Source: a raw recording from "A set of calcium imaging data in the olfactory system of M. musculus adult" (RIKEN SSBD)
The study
In vivo two-photon GCaMP imaging of the adult mouse olfactory system, comparing activity during nasal airflow and during odors at several dilutions.

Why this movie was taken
It is one trial of a concentration series that includes amyl acetate, ethyl hexanoate and blank trials, collected to compare odors and dilutions. The mouse is living and tracheotomized, with artificial sniffing (one cycle per 0.6 s, inferred). The odor is ethyl hexanoate 1:2700 (read from the file label). The cells are mitral/tufted cells expressing GCaMP3 (brighter when calcium rises); that these are dendrites in glomeruli is inferred. Both panels show the same 473 x 24 µm strip, 0.66 µm per pixel, enlarged 3x. Top: gray fluorescence, fixed contrast, lightly smoothed. Bottom: dF/F against the mean of 48-53 s, blurred by 4 µm: black no change, red +30%, yellow +80%, white +150% or more, blue -25%, cyan -50%. There are 202 frames, 0.109 s apart, each the mean of 3 scans, from 48.0 to 69.8 s of a 73 s recording. Odor onset was not recorded; about 55 s is inferred from other trials in the series. There is no breathing trace and no motion or bleaching correction; the detector offset is not subtracted. The recording was not chosen for its content and may be uneventful.

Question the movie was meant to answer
Does fluorescence in this strip change around or after the inferred odor time, and if so where, in which direction and for how long?

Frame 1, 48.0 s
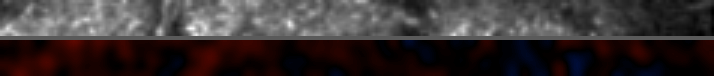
Mitral and tufted cells, the output neurons of the olfactory bulb, fill this strip with GCaMP3-labelled processes. The dense, mottled fluorescence is probably their dendritic tufts packed into several neighbouring glomeruli. Darker gaps interrupt it and could be glomerular borders or blood vessels, and labelling thins out at one end of the strip.

From other work, each glomerulus collects axons of sensory neurons expressing one odorant receptor. Their glutamate depolarizes the tufts, and calcium enters through NMDA receptors and voltage-gated channels, while periglomerular and granule cells supply inhibition. An odor can therefore excite some glomeruli and suppress others. Because the mouse is tracheotomized, artificial sniffing sets nasal airflow independently of its breathing, and airflow alone can drive sensory neurons that are mechanosensitive. The trial asks whether dilute ethyl hexanoate, an ester, adds to or subtracts from that activity.

At 48.0 s, about 7 s before the inferred odor time, the dendrites are near rest. Calcium signal sits slightly above the baseline mean over much of the well-labelled neuropil, with small dips mostly toward the sparsely labelled end, where low photon counts make dF/F noisy. The weak, widespread rise might be one phase of the sniff cycle, but slight tissue movement or noise could also produce it; one frame cannot decide.

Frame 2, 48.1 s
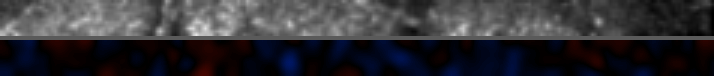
The mitral and tufted dendrites are still in their pre-odor state, and no glomerulus-sized response has begun. The weak, widespread rise of the previous frame has subsided within 0.11 s. Much of the middle of the strip now averages about 2% below its baseline mean, while small patches stay slightly above it, including one in the bright neuropil beside the dark gap nearer the well-labelled end.

The change is only a few percent, but regions as large as whole presumed glomeruli shift together, which independent photon noise would not do. Its speed does not rule out calcium. Purified GCaMP3 loses half its signal in about 0.13 s at 37 °C once calcium is removed (PMC4630588), and the baseline mean is not zero calcium, so a small partial fall from above to below it is possible in one or two frames. A fading airflow-driven pulse is therefore a reasonable guess, with slight focal movement as the alternative. A rhythm locked to airflow would have to recur about every 0.6 s, or 5 to 6 frames, to be credible.

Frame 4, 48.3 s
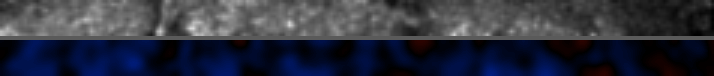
The tufts across most of the well-labelled strip now dip together, well before the inferred odor time. GCaMP3 fluorescence was mixed at 48.1 s, fell mostly below the baseline mean one frame later, and is a little lower and more even now, averaging only about 4–6% down. Only small patches, beside the second dark gap and toward the sparsely labelled end, stay slightly above it.

The decline keeps its direction over about 0.3 s and spans several presumed glomeruli, so it is an ordered change. It could be the falling phase of an airflow-driven cycle, with calcium being cleared as sensory input wanes; half a sniff cycle would last just this long. A glomerulus-specific inhibition would be less uniform. Movement within the image plane is a poorer explanation, because the tissue's fine structures keep their places to well under a micrometer, but a small shift in depth could still dim the whole strip. A sniff rhythm predicts recovery by about 48.6 s.

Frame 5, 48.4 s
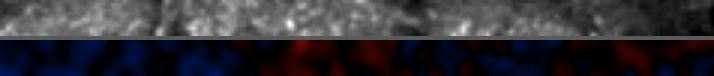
The shared dip is ending, unevenly. Dendrites in the middle of the strip, between the two dark gaps, move from about 4% below to about 3% above their baseline mean within one frame, and one small patch exceeds +10%. Patches toward the sparsely labelled end also rise. Tufts at the well-labelled end, and much of the neuropil just past the second gap, stay slightly low.

A quick rise is what calcium entry would produce, because GCaMP3 brightens faster than it dims. Airflow-driven input reaching the middle glomeruli first or more strongly could explain the unevenness, since glomeruli differ in their sensitivity to airflow and in the timing of their input. A sideways shift of the tissue is too small here to lift a whole region, although a change of depth that differs along the strip is not excluded. The middle would need to brighten again near 49.0 s to support a sniff rhythm. With the inferred odor time still over 6 s away, this is part of the pre-odor fluctuation.

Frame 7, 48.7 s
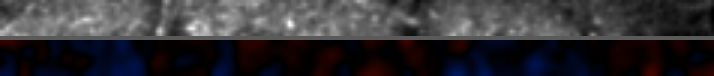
The presumed dendritic tufts complete a brief, weak upswing and drift back toward baseline, with no sustained response. The rise that began in the middle glomeruli broadened at 48.5 s to fill most of the region between the two dark gaps. The well-labelled end recovered from its dip to near baseline, and patches rose toward the sparsely labelled end. By 48.7 s the middle has faded to scattered small rises, and dips return near the first gap and beyond the second.

This recovery came about when a sniff rhythm predicted, roughly 0.55 s after the weak rise at 48.0 s, so airflow-driven input gains support. The middle averages only about +4% at its crest and +1% one frame later, a loss small enough for GCaMP3 to follow as calcium is cleared. One repeat is not yet a rhythm, and slight movement in depth could still add to it. The test is whether the middle brightens again near 49.0–49.1 s.

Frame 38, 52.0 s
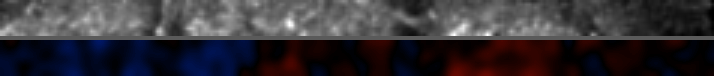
The mitral and tufted cells are being driven in a regular rhythm, still about 3 s before the inferred odor time. Crests return every 0.6 s across the well-labelled part of the strip, matching the inferred sniff cycle; the middle brightened at 49.1 s, as the rhythm required. The tufts past the second gap and in the middle crest first, and those at the well-labelled end and past the first gap follow by about one frame. Airflow-driven input arriving at different times or strengths in different glomeruli could produce this order. Respiration-locked activity in the bulb has been attributed mainly to the sensitivity of sensory neurons to air pressure (PMC8007577).

A slower swell rides on the rhythm. From about 49.2 to 51.0 s the well-labelled end and the presumed glomerulus past the first gap both brighten, cresting near +10% at 49.8 and 50.4 s, while the middle does not share it. By 51.8–52.0 s both are about 4–8% below baseline. Spontaneous network activity or a changing airflow drive could cause this. The tufts just past the second gap are rising again now, to about +4%. In-plane tissue movement is too small to explain the rhythm. Any odor response must exceed both the pulses and this slow swell, and outlast a cycle.

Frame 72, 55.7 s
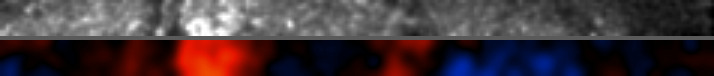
The odor period opens with excitation in one place and loss of the sniff rhythm in others. The 0.6 s pulses continue to about 54.5 s; the next crest, due near 55.1 s, fails in the middle and past the second gap. The tufts past the second gap then hold about 6–9% below baseline, at or slightly below the usual trough of their cycle. Airflow-driven excitation has probably been withdrawn from these glomeruli, either because the odor suppresses their sensory neurons or because interneurons cut transmitter release from their axons.

A narrow labelled process at the near edge of the second gap brightens from 55.05 s, reaching about +10%. The mitral and tufted dendrites in the presumed glomerulus just past the first gap hover near baseline until 55.5 s, then climb within two frames to an average near +35% and a peak above +40%, while their bright structures keep their places. This local, fast onset favors strong sensory input over tissue movement. It comes about 0.7 s after the inferred odor time, so ethyl hexanoate reaching its receptors with a sniff is the probable cause, but one upswing cannot establish duration.

Because the tufts past the second gap dim before that large rise, lateral inhibition from this glomerulus is unlikely to have started it. The well-labelled end also misses its crest near 55.1 s and stays low until it recovers at 55.7 s.

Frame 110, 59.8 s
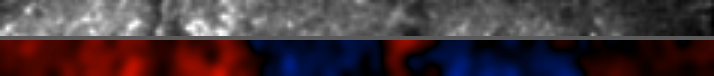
The mitral and tufted cells have settled into opposed states: some glomeruli pulse strongly above baseline, while others have lost their sniff rhythm. The presumed glomerulus past the first gap crests near +35% at 55.8 and 56.9 s, then its pulses shrink to about +22% by 59.4 s. Such a decline is expected if sensory neurons adapt or periglomerular inhibition builds up. The well-labelled end joins from about 56.3 s and grows instead, cresting near +26% from 58.2 s onward. Its 0.6 s pulses are larger than before the odor, as expected if each sniff delivers more of it. The sparsely labelled end also rises from about 56 s, with crests near +7% that its dim fluorescence probably understates.

The tufts past the second gap stay about 6% below baseline, and those in the middle about 4–5%. In both, the rhythm shrinks to about a quarter of its earlier size, while airflow evidently continues, because other glomeruli still pulse. Bleaching or a steady focal shift would not erase the rhythm so selectively. In other mice, suppressed mitral and tufted calcium nearly always came with reduced glutamate input (PMC8059884), so loss of sensory excitation is a stronger candidate than lateral inhibition of the dendrites themselves.

The narrow process beside the second gap stays bright throughout and pulses at the sniff rate, which suggests calcium in a separate labelled structure more than displacement.

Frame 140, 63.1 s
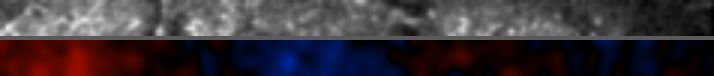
The pattern of activity has been redrawn, probably because the odor has gone or is going. At 60.9 s the tufts past the second gap leave their suppressed level within a frame or two and resume 0.6 s pulses, whose crests grow to about +8% at 62.9 s. So abrupt a return of rhythm favors restored sensory drive over a returning focal plane. The narrow process beside the second gap fades over the next second, and the sparsely labelled end returns to baseline by about 62.6 s.

The presumed glomerulus past the first gap gives its last clear pulse, near +17%, at 60.5 s. It is below baseline from 61.3 s through most of the next cycles, reaching about −11% at 62.6 s, and nears baseline again by 63.1 s. Odor removal fits the timing; earlier adaptation or accumulated inhibition may have weakened it beforehand.

The well-labelled end does the opposite. Its pulses reach their largest size, about +34% at 61.2 s and +32% at 61.8 s, just as its neighbors are released, and then shrink to about +10% by 63.0 s without losing their excess. Relief from inhibition, or a falling odor concentration that suits its receptors better, could cause this late peak. Dendrites between the gaps stay 4–8% low with only a weak rhythm, although their neighbor has quieted, so inhibition from that glomerulus alone is a poor explanation.

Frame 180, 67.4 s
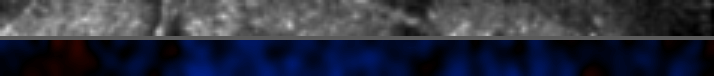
The sustained odor response has ended, and mitral and tufted dendrites have returned to sniff-rate pulsing. At the well-labelled end, pulses still crest near +13% at 63.5 s and +11% at 64.2 s, with troughs slightly above baseline. From 64.5 s the troughs fall below baseline and the excess is over, although single pulses reach about +8% at 65.4 s and +7% at 67.2 s. This region thus outlasts the glomerulus past the first gap by about 3 s. Odor clearance, receptor adaptation or accumulated inhibition could end it.

The remaining pulses are probably airflow-driven input. They keep the 0.6 s period and the pre-odor order, with tufts past the second gap rising first, at 67.0 s, and the well-labelled end following at 67.2 s. Past the second gap the crests decline from about +6% to near baseline. The glomerulus past the first gap also pulses, but from a level that mostly lies below baseline.

Dendrites between the gaps average about 6% low, with a reduced rhythm. With both excited glomeruli quiet, ongoing lateral inhibition from them is a poor explanation. Lingering post-odor suppression is possible, but slow focal drift or bleaching could contribute.

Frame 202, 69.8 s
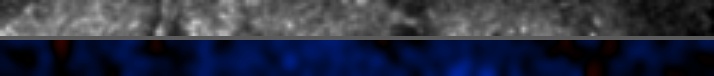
The mitral and tufted dendrites end the recording without a sustained odor response, but the sniff-rate pulse still recurs through every cycle. Crests come near 67.6, 68.3, 68.9 and 69.5 s. After a strip-wide low at 69.1–69.3 s, tufts past the second gap rise by 69.5 s, and the well-labelled end and the presumed glomerulus past the first gap reach only about +4% at 69.6 s; nearly all are low again by 69.8 s. Pulses this small, with the same period and order as before the odor, are consistent with airflow-driven input alone. A fall over 0.2–0.3 s is within GCaMP3's reach, so movement is not needed to explain it.

The glomerulus past the first gap pulses about as strongly as before the odor, around a mean about 3% low, so it still receives airflow-driven input. Most dendrites between the gaps stay about 1–7% low through the cycle, but on average they have begun to recover. Steady bleaching would deepen the dip, not shrink it, so slowly lifting suppression gains a little support, though focal drift remains possible. The best evidence for odor responses remains the earlier sustained excitation, together with the loss of rhythm past the second gap; one trial cannot establish that ethyl hexanoate caused them.

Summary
Mitral and tufted cells carry the output of olfactory bulb glomeruli. From other work, sensory axons excite their tufts while local interneurons inhibit them, and GCaMP3 reports the calcium that follows. Before 55 s the presumed tufts pulse every 0.6 s, the inferred sniff cycle, by a few percent. Tufts past the second gap and in the middle crest about a frame before those at the well-labelled end and past the first gap. A slow swell to about +10% passes through the latter two at 49.2–51.0 s. In-plane movement is too small to produce this rhythm.

From about 55.0 s the pattern splits. The presumed glomerulus past the first gap rises to about +35% by 55.8 s, pulses with declining size, and falls below baseline by 61.3 s. The well-labelled end starts near 56.3 s, builds in pulses to about +34% at 61.2 s, and loses its excess near 64.5 s. The sparsely labelled end (about 56–62.5 s) and a narrow process beside the second gap (55.05–61.5 s) brighten modestly.

Past the second gap and in the middle, the rhythm nearly vanishes from 55.0 s, leaving these tufts about 6% and 4% below baseline. Past the second gap it returns abruptly at 60.9 s; the middle recovers only partly.

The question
Largely answered. Fluorescence changes in both directions at the inferred odor time. Four places brighten: the glomerulus past the first gap (55.6–61 s), the well-labelled end (56.3–64.5 s), the sparsely labelled end (56–62.5 s) and the narrow process beside the second gap (55.05–61.5 s). Tufts past the second gap dim and lose their sniff pulses from 55.0 to 60.9 s. The middle dims by about 5% and stays low.

In a blank trial of the same field the pulses past the second gap and in the middle continued almost unchanged and neither the sparsely labelled end nor the narrow process brightened for seconds. This supports an odor effect and argues against bleaching. Three amyl acetate trials weakened the pulses past the second gap less completely. One caution concerns the glomerulus past the first gap: in the blank it also rose, to about +27%, for some 2 s from 56.5 s. Its later, briefer rise there differs, but this region can be active without a new odor. Without a recorded odor onset or repeats of this dilution, attribution to ethyl hexanoate is probable but unproven. Percentages are underestimates because the detector offset was not removed.

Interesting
1. Suppression appears as loss of the airflow rhythm. Tufts past the second gap stay near the trough of their cycle for about 6 s while other glomeruli keep pulsing, then restart within a frame or two. I am confident of the change. Its cause could be reduced sensory drive; in other mice suppressed mitral and tufted calcium nearly always accompanied reduced glutamate input (PMC8059884). Imaging sensory-axon calcium or glutamate here, with GABA receptors blocked, would separate the causes.

2. The two strongest excited regions have different time courses: one starts abruptly and fades, while the other builds over about 5 s and peaks just as its neighbors are released. Receptor affinity, adaptation or inhibition could differ. I am fairly confident of the difference, but not of its cause. Repeats across dilutions would test it.

3. The 0.6 s pulses grow at the well-labelled end during the odor, as if each sniff delivers a packet. The rhythm is convincing, and its selective loss elsewhere makes a movement origin unlikely. Changing or stopping the sniff rate and imaging a calcium-insensitive marker would confirm that input drives it.

